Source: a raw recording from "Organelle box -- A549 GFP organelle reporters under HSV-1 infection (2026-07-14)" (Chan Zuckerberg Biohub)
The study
Live A549 human lung adenocarcinoma cells, each well carrying one GFP-tagged organelle marker, are left uninfected or infected with mCherry-tagged herpes simplex virus 1 (MOI 3) and imaged every 3 h on a spinning-disk confocal. The collection allows organelle markers to be compared with and without virus.

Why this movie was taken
It is one uninfected control field (well B2) of 18 for this marker; 32 infected fields were also filmed. Four panels show the same field. Top left: GFP marker, listed as EDC4 (P-bodies), but the name is doubtful; the pattern matches ATG101 (autophagosome formation sites) on other plates, so lines may have been swapped. Top right: label-free phase, one plane. Bottom left: the virus's mCherry channel, one plane; no virus was added here. Bottom right: Hoechst (DNA), one plane. Seven frames, at 0, 3, 6, 9, 12, 15 and 18 h after virus was added to the infected wells; 0.351 µm per pixel. GFP is a maximum projection that may not span the cells' whole depth. Fluorescence uses gamma 0.7 and fixed contrast, and the brightest parts can saturate. Bleaching, drift and focus are uncorrected. Cells can move, divide or detach unseen between frames.

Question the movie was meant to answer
How do the GFP pattern, cells and nuclei look over 18 h without virus, as a baseline for infected wells?

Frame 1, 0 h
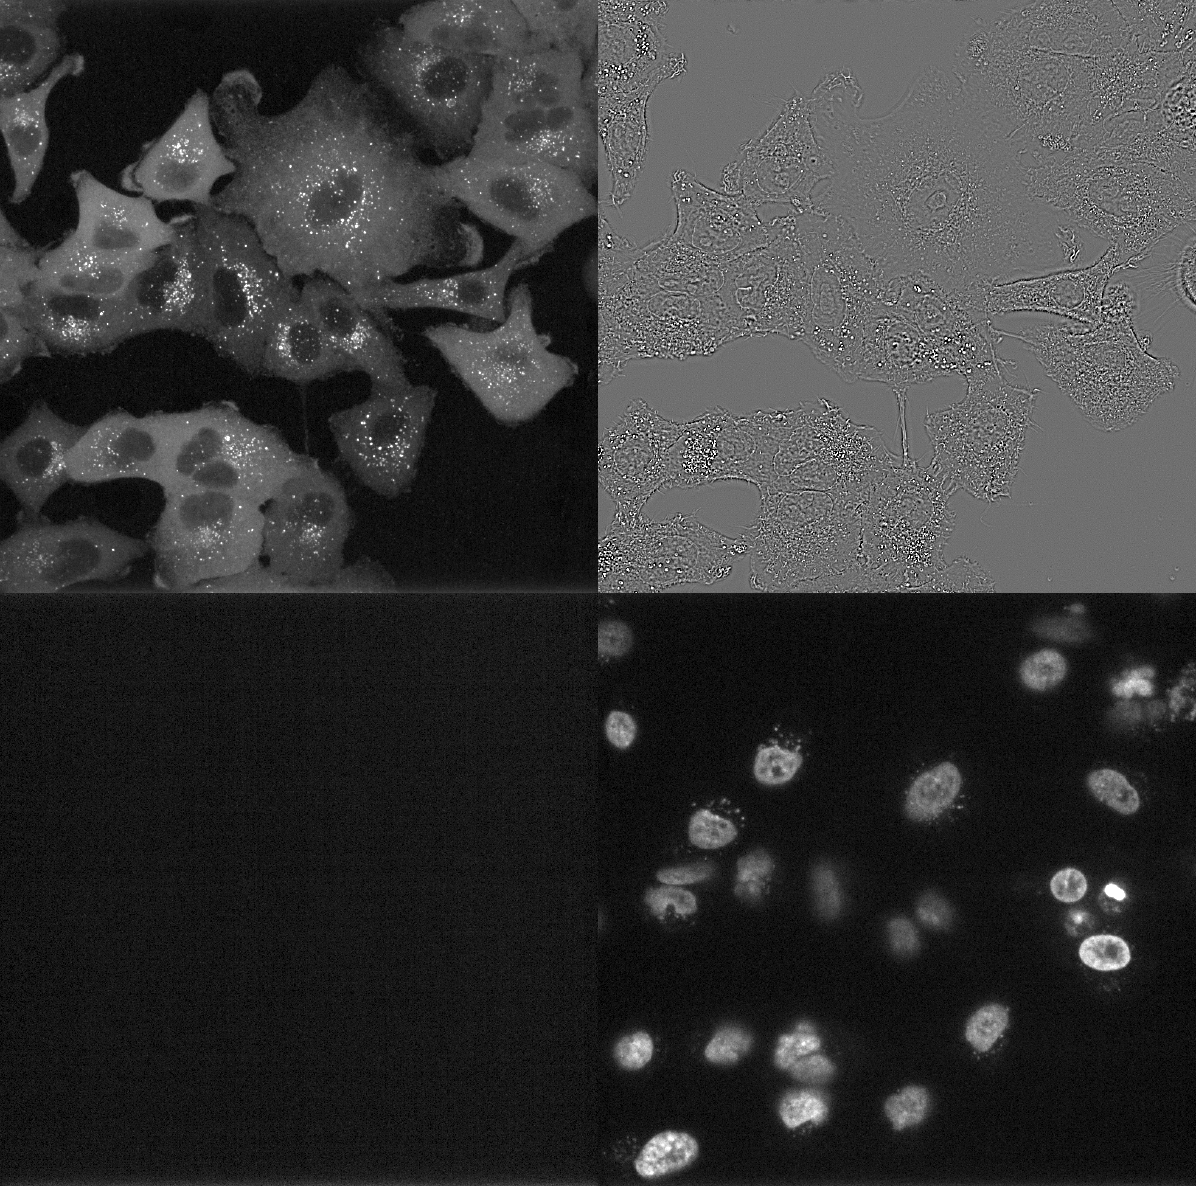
These A549 cells, derived from alveolar epithelium, are growing as a subconfluent, uninfected sheet in which spread cells touch neighbours and border open ground. Each partitions its tagged protein between a diffuse cytosolic pool, largely kept out of the nucleus, and many small puncta, often gathered on one side of the nucleus; the very large, flat cell carries them around its nucleus. If the tag is EDC4, the puncta are P-bodies, where mRNAs are decapped or stored; if it is ATG101, part of the ULK1 complex, they could mark sites where autophagosomes begin. The dense juxtanuclear crowding probably fits a membrane-associated compartment better than dispersed P-bodies, but cannot identify the protein.

Most nuclei are in interphase, with textured chromatin and dark areas that are probably nucleoli; several are lobed, and some cells appear to hold two nuclei. Hoechst-positive specks beside some nuclei could be dye in lysosomes, mitochondrial DNA or DNA debris. A compact, intensely stained body near the right-hand cells is probably pyknotic, so some death already precedes any treatment effect. Broad ruffles at a few margins suggest active, actin-driven edges. The absence of mCherry signal fits no virus. The coming hours test how much puncta, division and death vary without infection.

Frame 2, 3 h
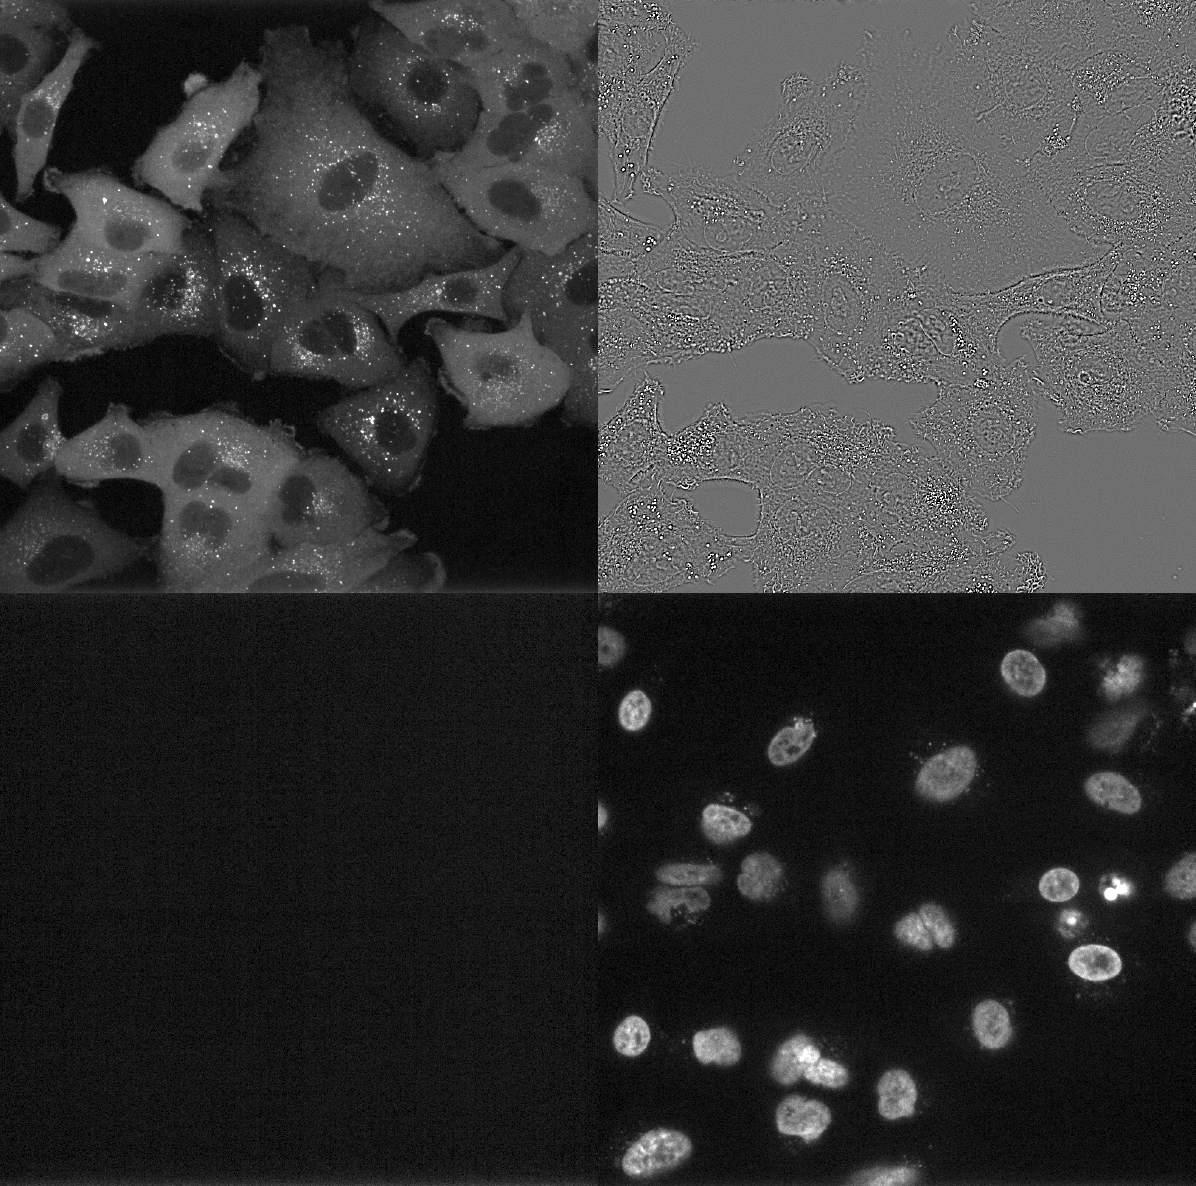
The sheet is remodelling by migration and spreading. The large flat cell has withdrawn both broad ruffles and become angular, extending toward the spindle-shaped cell below, while the lower group has advanced into open ground and a thin tether to the upper group has gone. Actin protrusion and myosin contraction probably drive these changes. At the right edge, where a rounded cell anchored by radiating fibres stood at 0 h, there is now flat, GFP-positive cytoplasm with two interphase nuclei. These are probably daughters of an unseen division that have respread, though cells could also have moved in across the field edge.

Puncta remain mostly beside nuclei, though those in the large cell look finer and less crowded, through turnover, redistribution or sampling depth. Two central nuclei now press together, but each keeps its own puncta cluster and a fine phase line runs between them, so they probably belong to two overlapping cells rather than one binucleate cell.

The compact pyknotic body now appears as several bright globules, which fits apoptotic fragmentation, while its neighbours keep intact nuclei. Death stays isolated, and mCherry remains absent.

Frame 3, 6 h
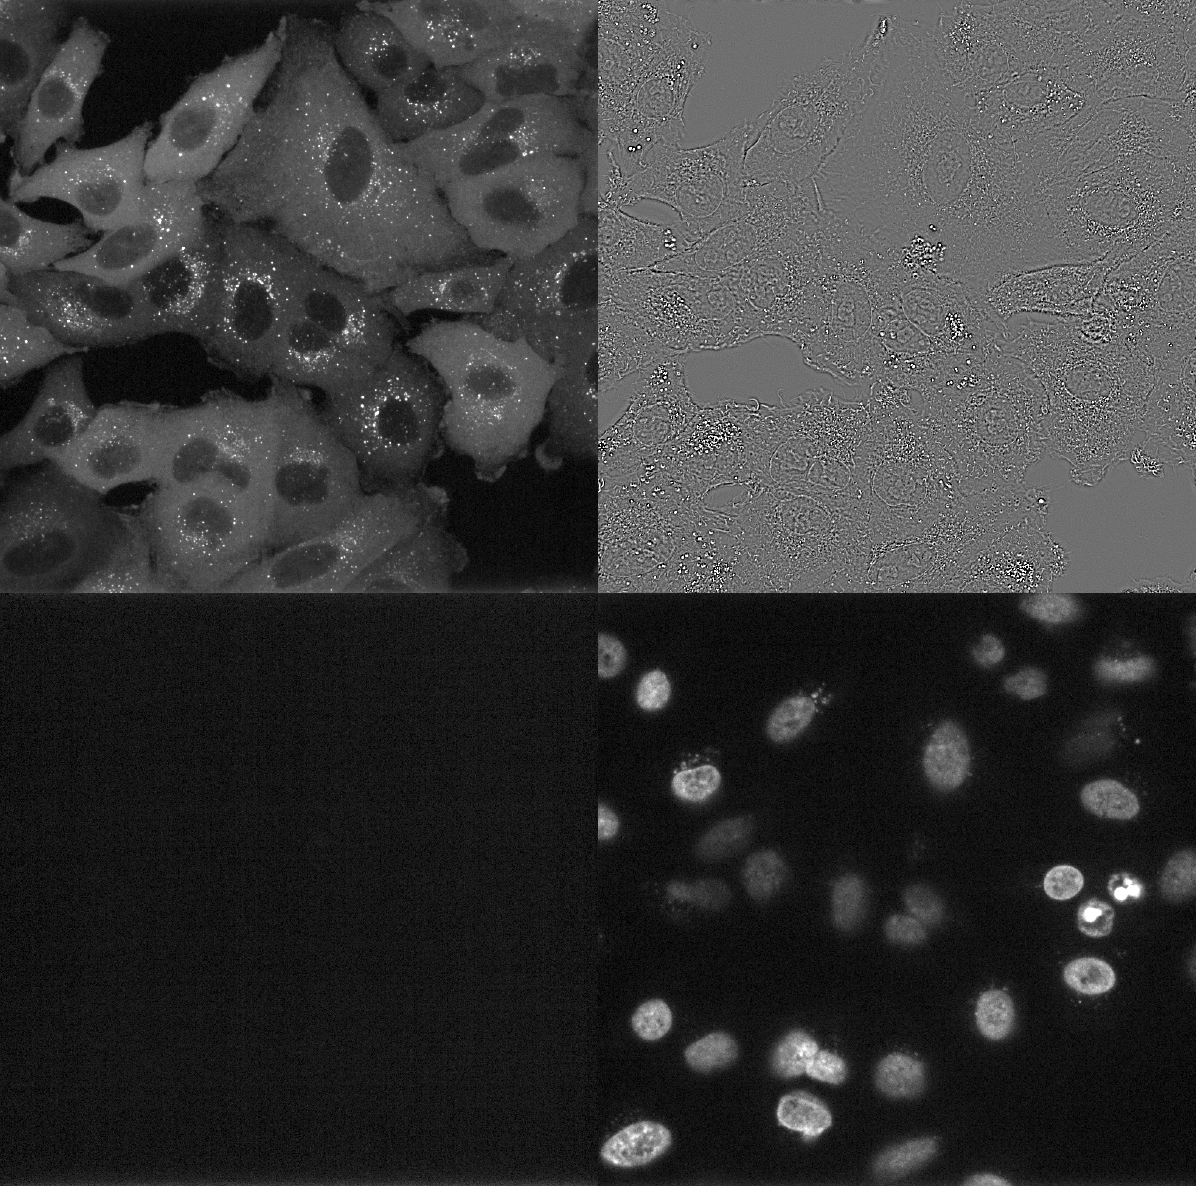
A division has almost certainly been completed. The single cell on the large cell's upper right flank has been replaced by two adjoining, smaller cells, each with a small interphase nucleus. A549 mitosis usually takes about an hour, so it fits between frames, though no mitotic figure was caught. Both daughters have puncta beside their nuclei, so the structures were inherited or reassembled quickly.

The sheet keeps closing up: the lower group now touches the central cells, splitting the open ground between them, and bare substrate has fallen from about a third of the field at 0 h to about a seventh. The large cell has narrowed and its nucleus has turned, while its upper left neighbour has elongated along its retreating edge. The spindle-shaped cell has shortened, probably by retracting its tail.

Beside the fragmented apoptotic body, a second rounded body now has a saturated Hoechst mass inside a dimmer shell. It was already present, less bright, at 0 and 3 h, so it may be condensing further, coming into focus, or sitting inside a neighbour. Elsewhere, puncta stay perinuclear, a phase boundary now separates the two central nuclei more clearly, and mCherry remains absent.

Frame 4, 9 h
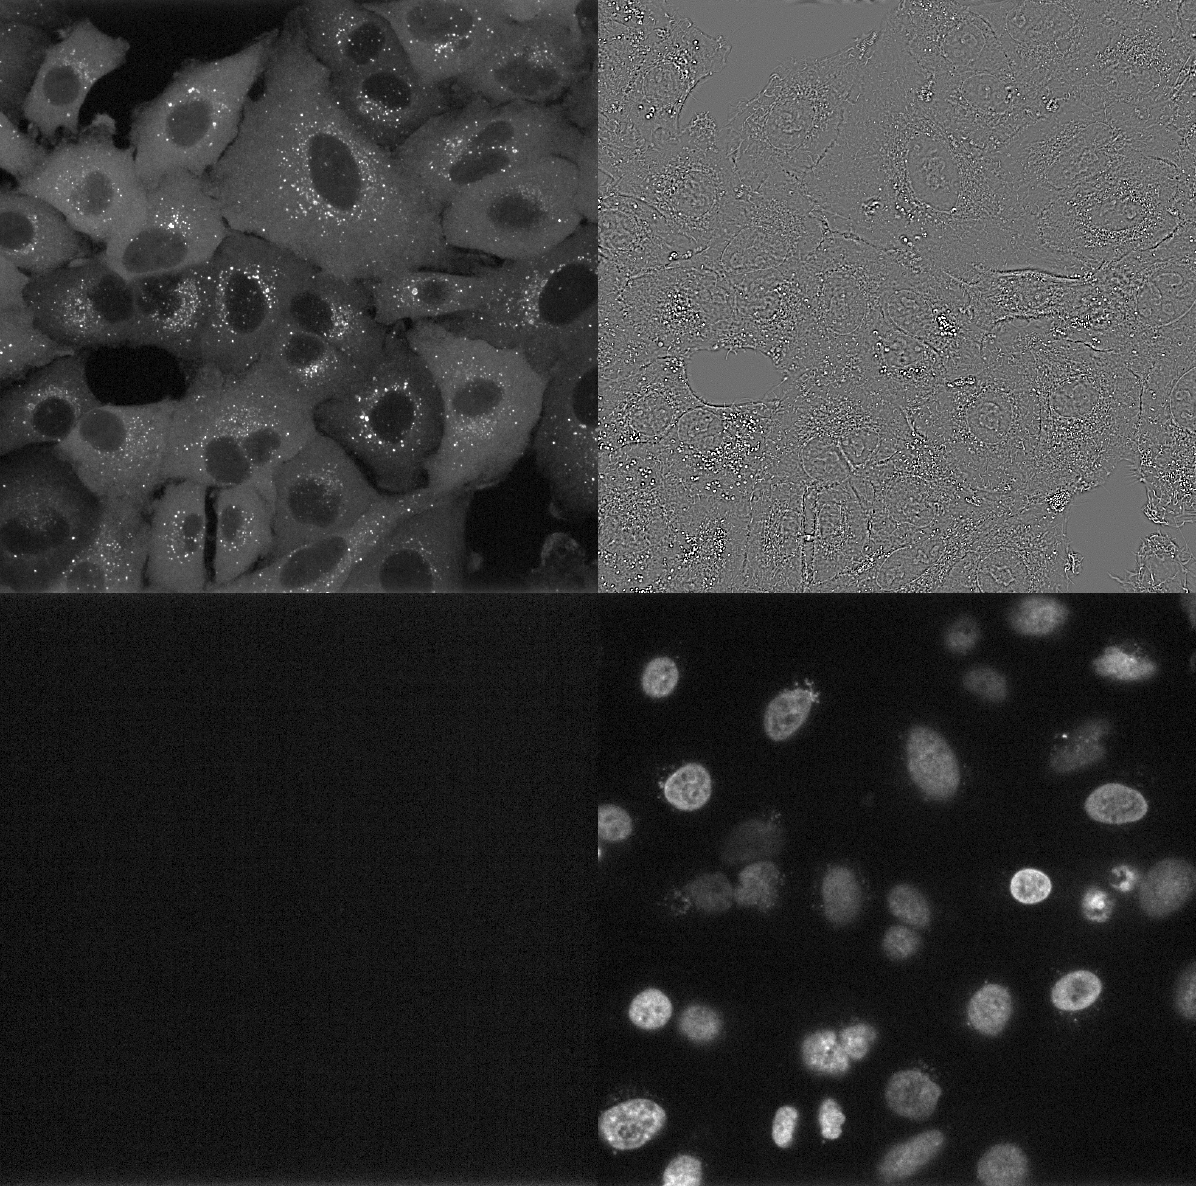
A second division is in its last step. The rounded-nucleus cell at the base of the lower group is gone, and two mirror-image cells lie in its place. Each has a small, narrow nucleus aligned along the straight cleft between them, and one thin bridge carrying a dense body crosses that cleft. This fits a midbody, so the daughters have furrowed but are probably still joined, awaiting abscission, with adhesion not yet rebuilt across the new boundary. Puncta sit beside both nuclei, again showing that they are inherited or quickly reassembled.

Neighbouring cells are closing the open ground, now about 8% of the field, leaving a smooth-edged hole that protrusion, perhaps with contraction around its rim, could produce. The pale right-hand cell has spread against its punctate neighbour. The large cell's nucleus has tilted, and its puncta crowd more closely around it.

Both dying bodies have lost much of their brightest condensed DNA signal, while the interphase nucleus beside them stays as bright as before. Degradation, possibly after engulfment, could explain this, but so could the bodies moving out of the imaged plane. The two central nuclei now lie apart with a phase boundary between them that runs on past both, so they belong to separate cells. mCherry remains absent.

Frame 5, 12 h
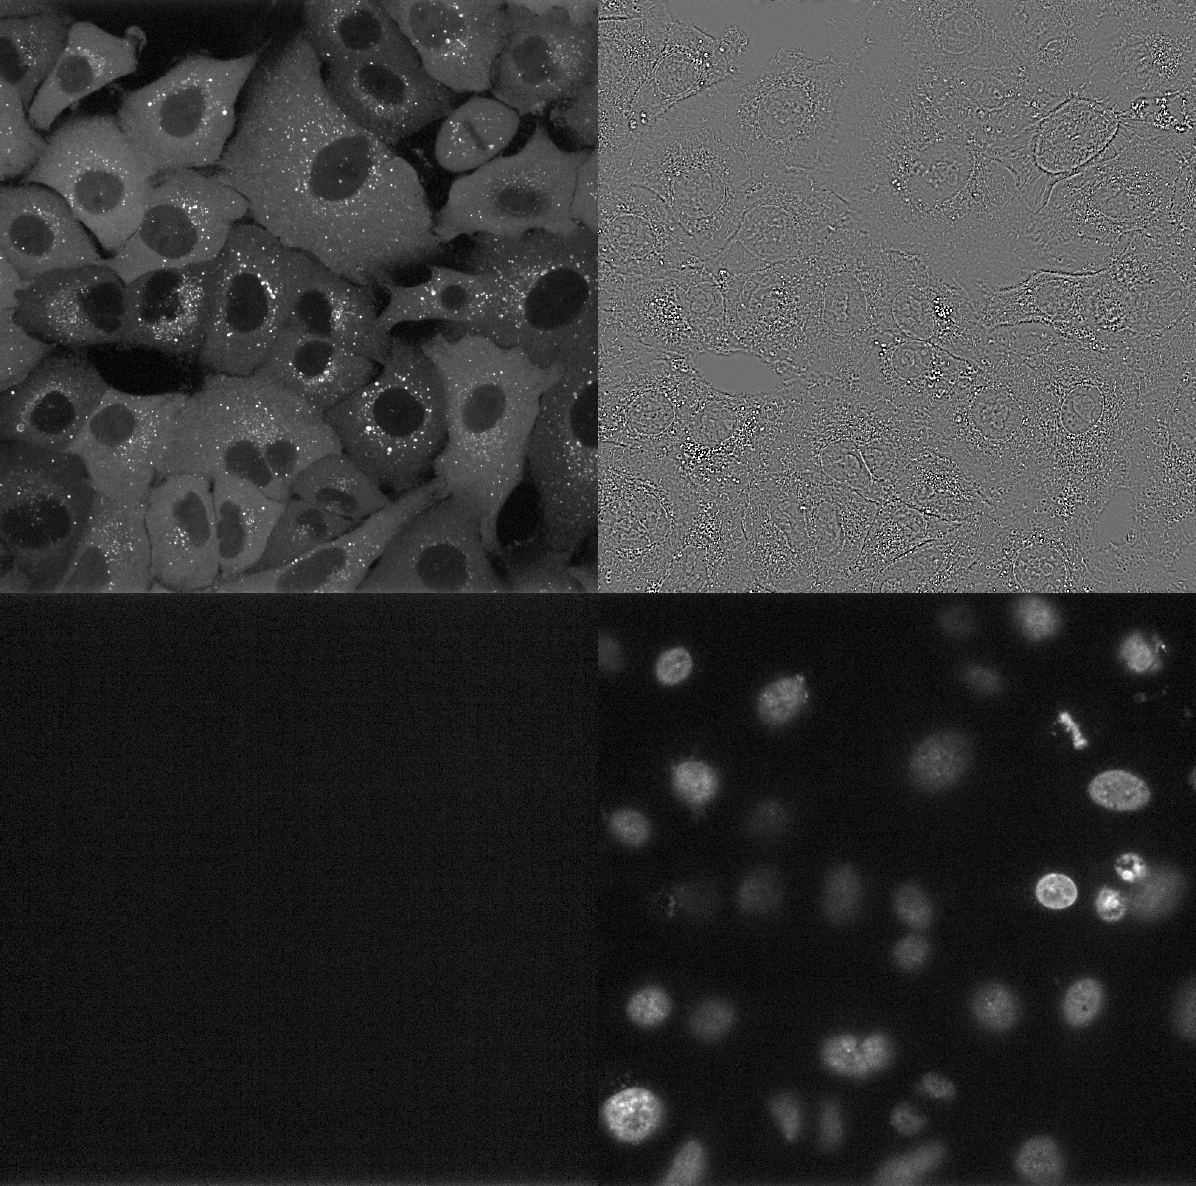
The uninfected cells keep cycling, and one division is caught in the act. The cell with the lobed nucleus beside the large cell has rounded up, and its chromosomes form a compact bar with no nuclear outline, which fits a metaphase plate seen edge-on. Rounding has opened gaps to its neighbours, leaving thin retraction fibres. Its bright puncta have roughly halved since 9 h, from about 32 to 15, and lie scattered, so they probably partly dissolve or disperse in mitosis. In other cells P-bodies disassemble in mitosis [PMC3534667] and ATG13 puncta, which mark autophagy initiation, are repressed [PMC7138195], although whether autophagy stays active then is disputed [PMC7282624]. The loss therefore does not identify the tag.

A third division has finished near the base of the lower group, where one nucleus has become two smaller ones in adjoining cells. Next to them, the 9 h daughters have closed their cleft and broadened, consistent with respreading and renewed adhesion. Neighbours are narrowing the smooth-edged hole and the lower-right gap.

One dying body shows a bright globule again, so focus probably contributed to its dimming at 9 h, while the other stays dim and may be degrading. mCherry remains absent.

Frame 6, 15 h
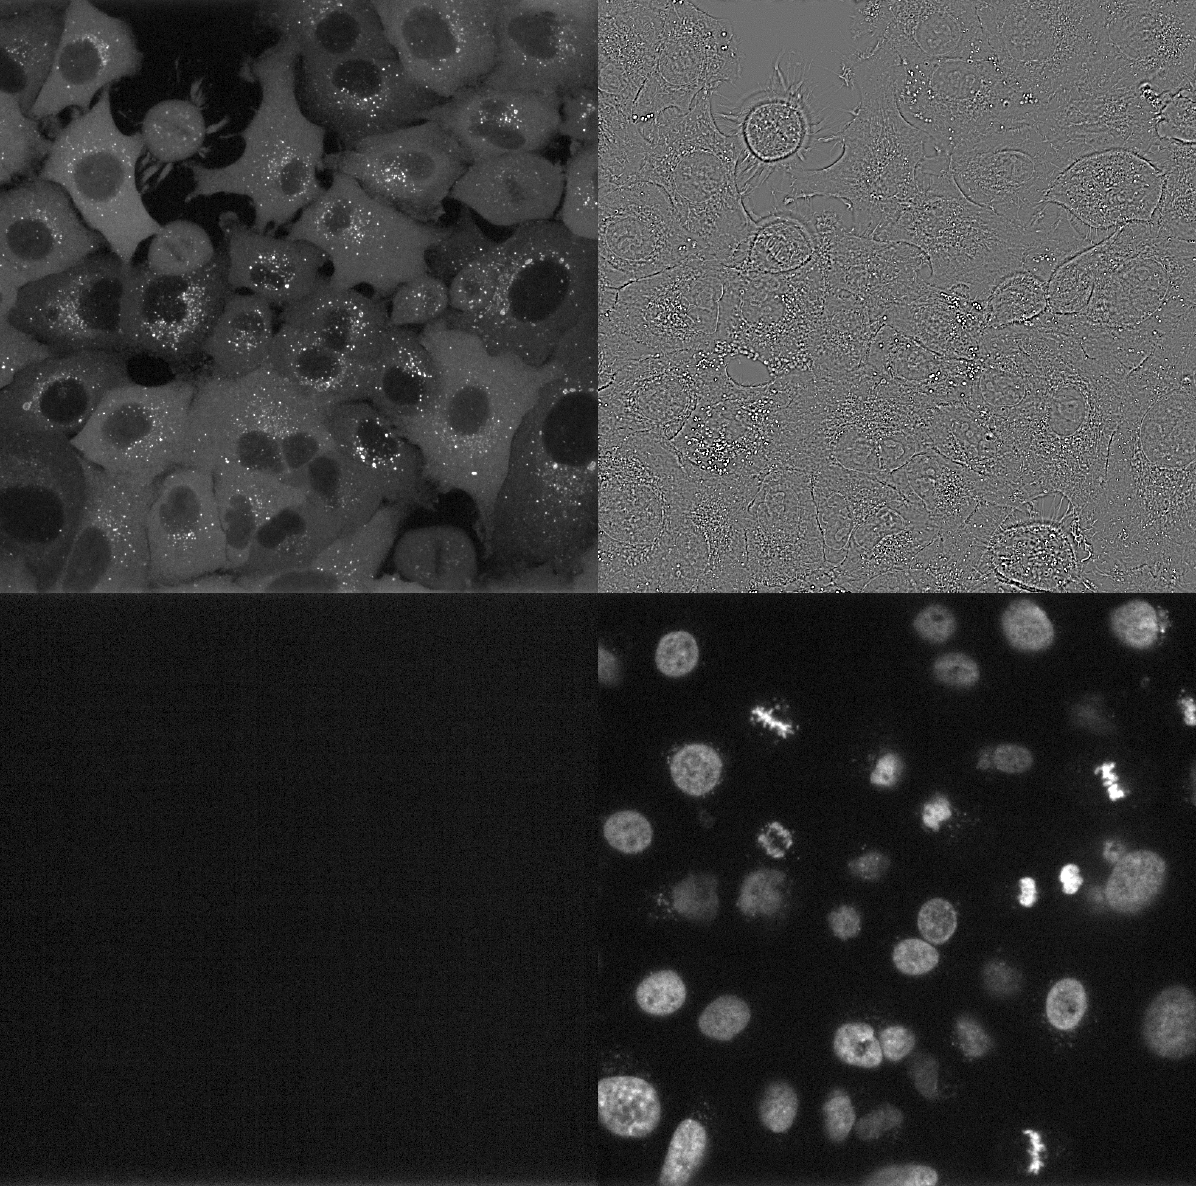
The uninfected cells have entered a burst of division, with six in mitosis at once. Three show metaphase plates edge-on, including one rounded cell anchored by retraction fibres. The cell beneath it has a chromosome ring, fitting prometaphase or a plate seen end-on, and a rounded cell cut by the right edge has condensed chromosomes. The spindle-shaped cell has separated its chromosomes into two compact masses in two rounded halves, in telophase. Two other uninfected fields show at most one clear mitosis at this time, so the burst is local and probably chance rather than synchrony from seeding or feeding.

The large flat cell has divided into two cells with small, bright nuclei, and its flattened area has partly become open ground. The 12 h metaphase cell has apparently divided too, as have a central cell and probably one near the lower group.

The four whole cells still in prometaphase or metaphase hold about 1 to 8 bright puncta each, against 6 to 31 three hours earlier, so dispersal comes before anaphase. The telophase pair together holds about 27, as many as the cell had at 12 h, so puncta either return by telophase or this cell lost few. In U2OS cells P-bodies reform only minutes after the nuclear envelope [PMC3534667], but one pair cannot identify the tag. The dying bodies look dimmer, but focus has shifted. mCherry remains absent.

